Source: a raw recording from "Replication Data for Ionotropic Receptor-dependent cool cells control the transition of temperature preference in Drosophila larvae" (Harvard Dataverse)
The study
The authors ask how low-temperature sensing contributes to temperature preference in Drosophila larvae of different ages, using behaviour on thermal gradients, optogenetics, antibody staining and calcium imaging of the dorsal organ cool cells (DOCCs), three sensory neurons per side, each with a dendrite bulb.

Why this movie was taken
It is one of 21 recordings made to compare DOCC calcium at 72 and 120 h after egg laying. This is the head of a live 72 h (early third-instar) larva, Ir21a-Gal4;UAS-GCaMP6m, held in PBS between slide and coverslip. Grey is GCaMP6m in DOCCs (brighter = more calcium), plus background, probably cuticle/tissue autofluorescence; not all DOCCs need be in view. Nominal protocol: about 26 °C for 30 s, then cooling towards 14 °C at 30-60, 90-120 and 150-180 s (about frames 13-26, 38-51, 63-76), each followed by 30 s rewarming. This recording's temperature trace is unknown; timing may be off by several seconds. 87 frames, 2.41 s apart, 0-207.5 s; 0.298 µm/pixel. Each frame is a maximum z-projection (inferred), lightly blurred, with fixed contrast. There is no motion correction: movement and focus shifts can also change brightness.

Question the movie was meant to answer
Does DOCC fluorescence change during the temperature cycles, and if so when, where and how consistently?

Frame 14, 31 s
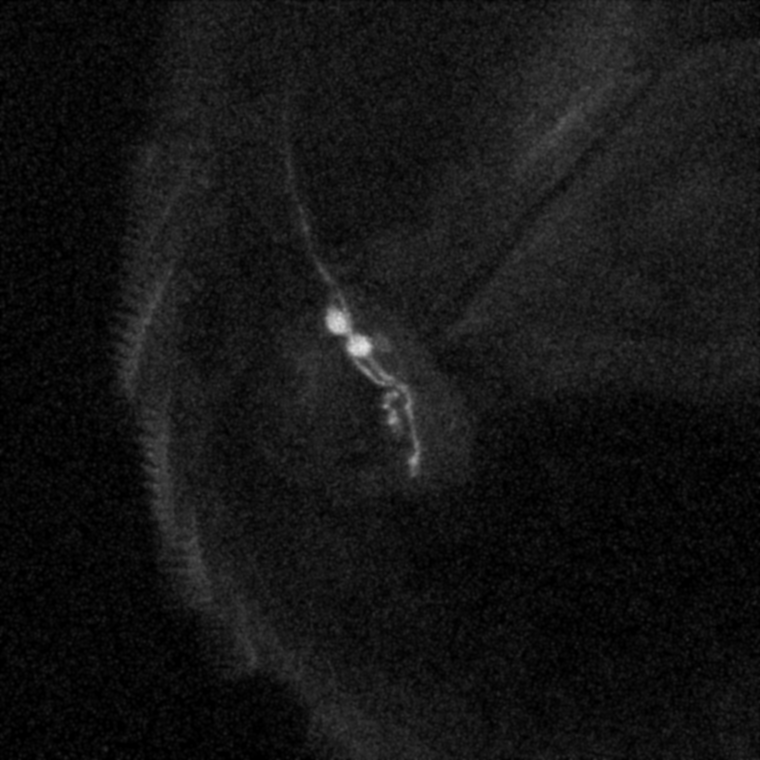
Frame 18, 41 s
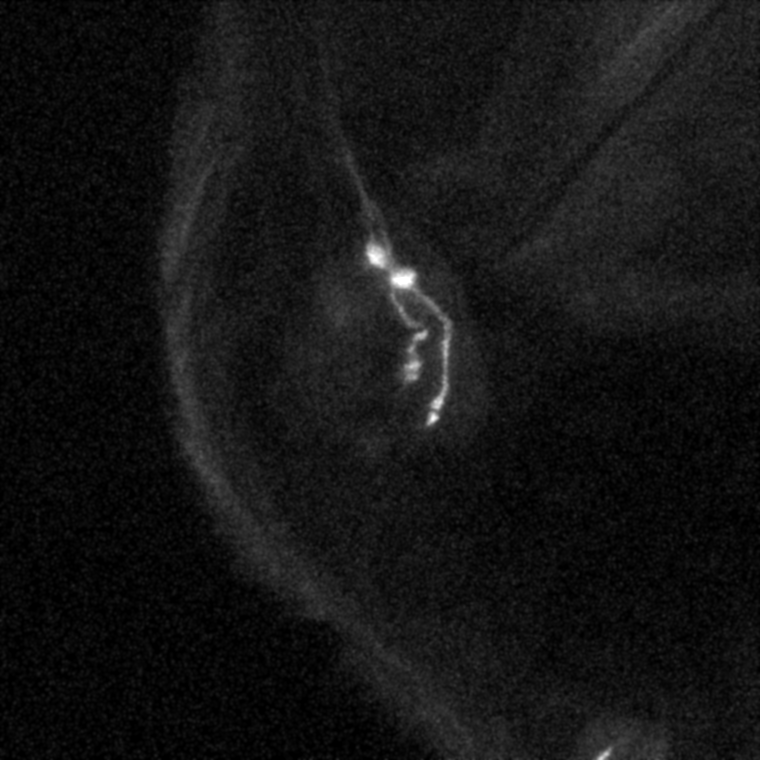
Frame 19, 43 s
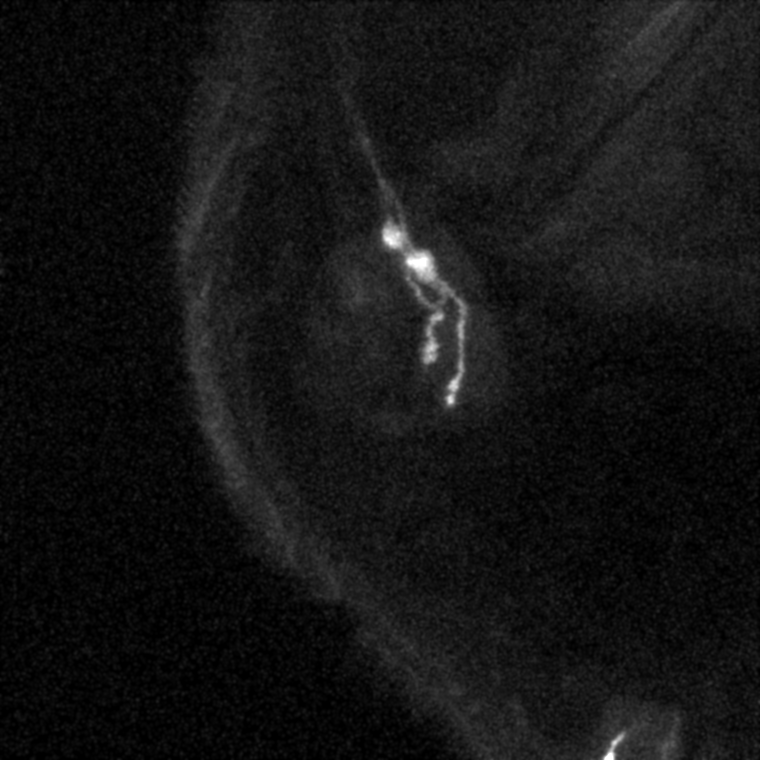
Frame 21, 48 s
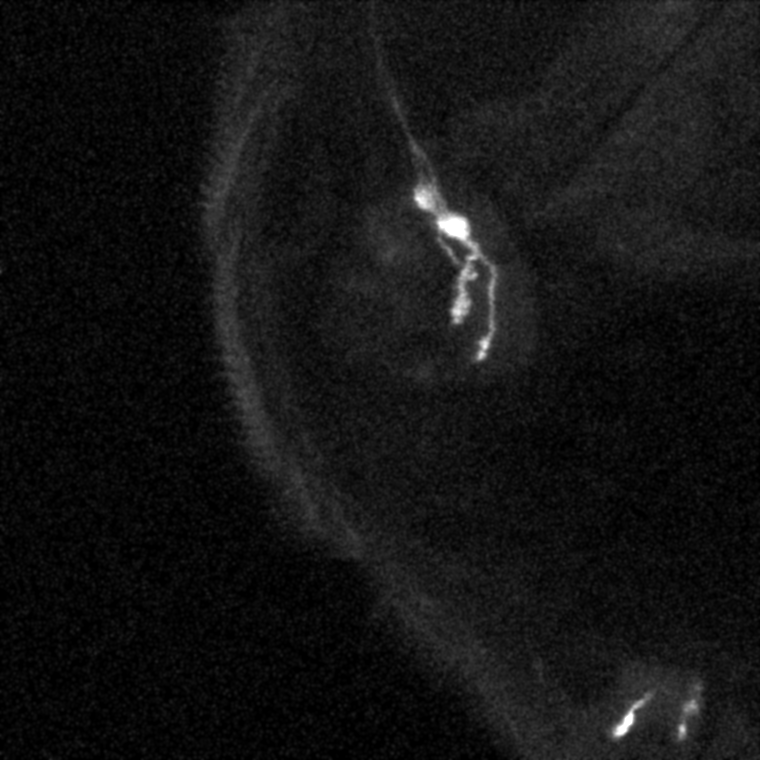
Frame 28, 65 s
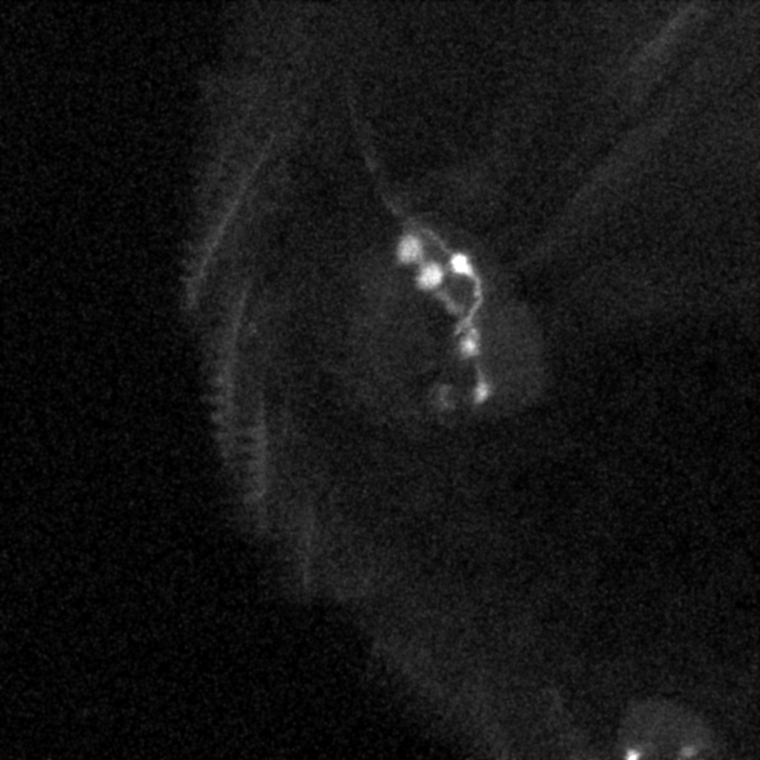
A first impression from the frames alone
Active phases shrink from both ends around nearly constant 60 s-spaced centres. The notes give onsets at about 31, 96-97 and 162 s (about 65 s apart) and switch-offs at about 75, 130 and 188 s (about 55 s apart). The phase midpoints are therefore near 53, 113 and 175 s, close to 60 s apart, which is the nominal period. A temperature cycle that simply drifts later would shift both edges the same way, and this did not happen. Inference: the cells report crossings of a level on a 60 s thermal wave, and the cold part beyond that level narrows each cycle. The stimulus may be getting warmer or weaker, or the DOCC threshold may move to colder temperatures through adaptation to repeated cold. The second option would be a history-dependent threshold. Sister recordings reportedly shorten too, which fits either option.

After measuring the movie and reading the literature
Cold-cell calcium bouts get shorter each cooling cycle
When fly larvae were cooled three times in a row, the calcium bouts of their cold-sensing cells were shorter in the second and third cooling than in the first in all five recordings that could be timed, but because the temperature at the animal is unknown this may come from the cooling device rather than from the cells.

The cause of this effect could not be tested: the temperature at the larva is unknown, and the internal proxies tried did not decide. What follows separates what is seen from what is inferred.

Seen: dorsal organ cool cells brighten during cooling and dim on rewarming, and their bright phases shorten. In the main movie they last 45, 32 and 23 s at half height, beginning later (67 and 66 s apart) and ending earlier (53 and 57 s apart), with centres 60.2 and 61.6 s apart. Two soma regions and a dendrite tip agree. Across five recordings of larvae at two ages, the next phase is shorter in 10 of 10 comparisons, and in 50 of 50 when five relative heights are used. One fixed-level measurement disagrees: other8 at level 0.20 does not shorten at its last step. A sixth recording, other5, could not be timed. The 'constant centre' part is less general: spacing is within 3 s of 60 s in 7 of 10 intervals.

Could image processing make this? The frames are maximum projections with blur and a display ceiling. Projection and movement can change brightness when a cell leaves the stack, and they distort other4, but would not make both edges move inward in several larvae. Saturation clips plateaus; the result holds at 25% and 75% height. Bleaching would not delay a half-height onset.

Inferred: I prefer a changing stimulus, at about 60%. The cooler was home-made, with temperature monitored and no feedback control described. Warm troughs 1 and 2 lie well below the starting level in 3 of 5 recordings, as if rewarming overshot. Against this, troughs do not deepen steadily, and other4's third trough is above its start. Tissue displacement in the stillest sister movie narrows at a fixed level (32, 26, 20 s), but not clearly once linear drift is removed (29, 26, 27 s), and head motion in the main movie does not shrink steadily.

A threshold moving colder with repeated cold therefore remains open. Peaks fall after the first cycle. The source paper's report of only a subtle decline in 60 s of held cold speaks against strong desensitisation, but does not test repeated cold.

The nearest paper opened is the source. By caption, Fig 3C plots mean traces from this set and Fig 3D compares peak size in two coolings; the passages read do not discuss duration. Related papers opened in part did not describe it either. What is left is a measured shortening with unknown cause, and a caution against comparing cycles here without the temperature log.

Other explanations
1) History-dependent threshold or desensitisation of the cold receptors: about 25%, alone or added to a stimulus change. For: peaks fall (0.84, 0.67, 0.66 main; 0.82, 0.68, 0.63 other3); detrended other3 displacement keeps near-constant width in cycles 2-3 (26, 27 s) while calcium still shortens (40, 35 s). Against: only subtle decline during 60 s held cold in the source paper, though that tests held cold, not repeated cold. Untested without temperature. 
2) Mixed response to rate of cooling and level: about 7%. For: DOCCs reported sensitive to a few millidegrees per second. Untested. 
3) Irregular hand switching of the cooler: about 5%. Against: 10 of 10 comparisons shorten in the same direction; but switching times are unknown. 
4) Bleaching, focus, movement or projection: about 3%. Against: per-cycle heights, three regions and several larvae agree; bleaching would not delay a half-height onset. Movement does distort other4 and the plateau shape of main.

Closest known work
Nearest: PMC8055001 (source; opened, passages and Methods): same recordings; reports on with cooling, off with warming, and peak size. Left as new: the measured shortening per cycle, cause unknown. 
PMC11459462 (opened in part): same lab and cooler; A-type and B-type DOCC kinetics and hypertonicity; no cycle-to-cycle shortening in passages read. 
PMC9701816 (opened, Methods passage): same cooler, range about 12-28 C. 
PMC4851551 (opened, passages): DOCCs follow a 14-20 C sinusoid; no threshold shift found in passages read. 
PMC10641456 (opened, passages): DOCC calcium across development with PID-controlled temperature; no cycle-to-cycle narrowing in passages read. 
PMC12377508 (not opened; search abstract): C. elegans neuron adjusts receptors to temperature experience; parallel only. 
Klein et al. 2015 and Budelli et al. 2019, cited in these papers, were not opened.

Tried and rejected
Other3 tissue displacement as a thermometer: narrowing of the proxy depends on whether linear drift is removed, so withdrawn as evidence. Main head movement as a proxy: muscle and thermal motion are mixed; half-times 40.5/67.5, 100.3/121.7, 156.9/184.1 s give widths 27, 21, 27 s, which do not shrink steadily. Dim-tissue brightness as a thermometer: dominated by focus and movement. Displacement in other8 and other2: drift or failed registration. other5 by tip tracking: three responses, edges unreliable. other4 frame registration failed. An earlier claim that all five recordings have darker warm troughs than the start was narrowed to 3 of 5 after re-measurement with equal statistics.

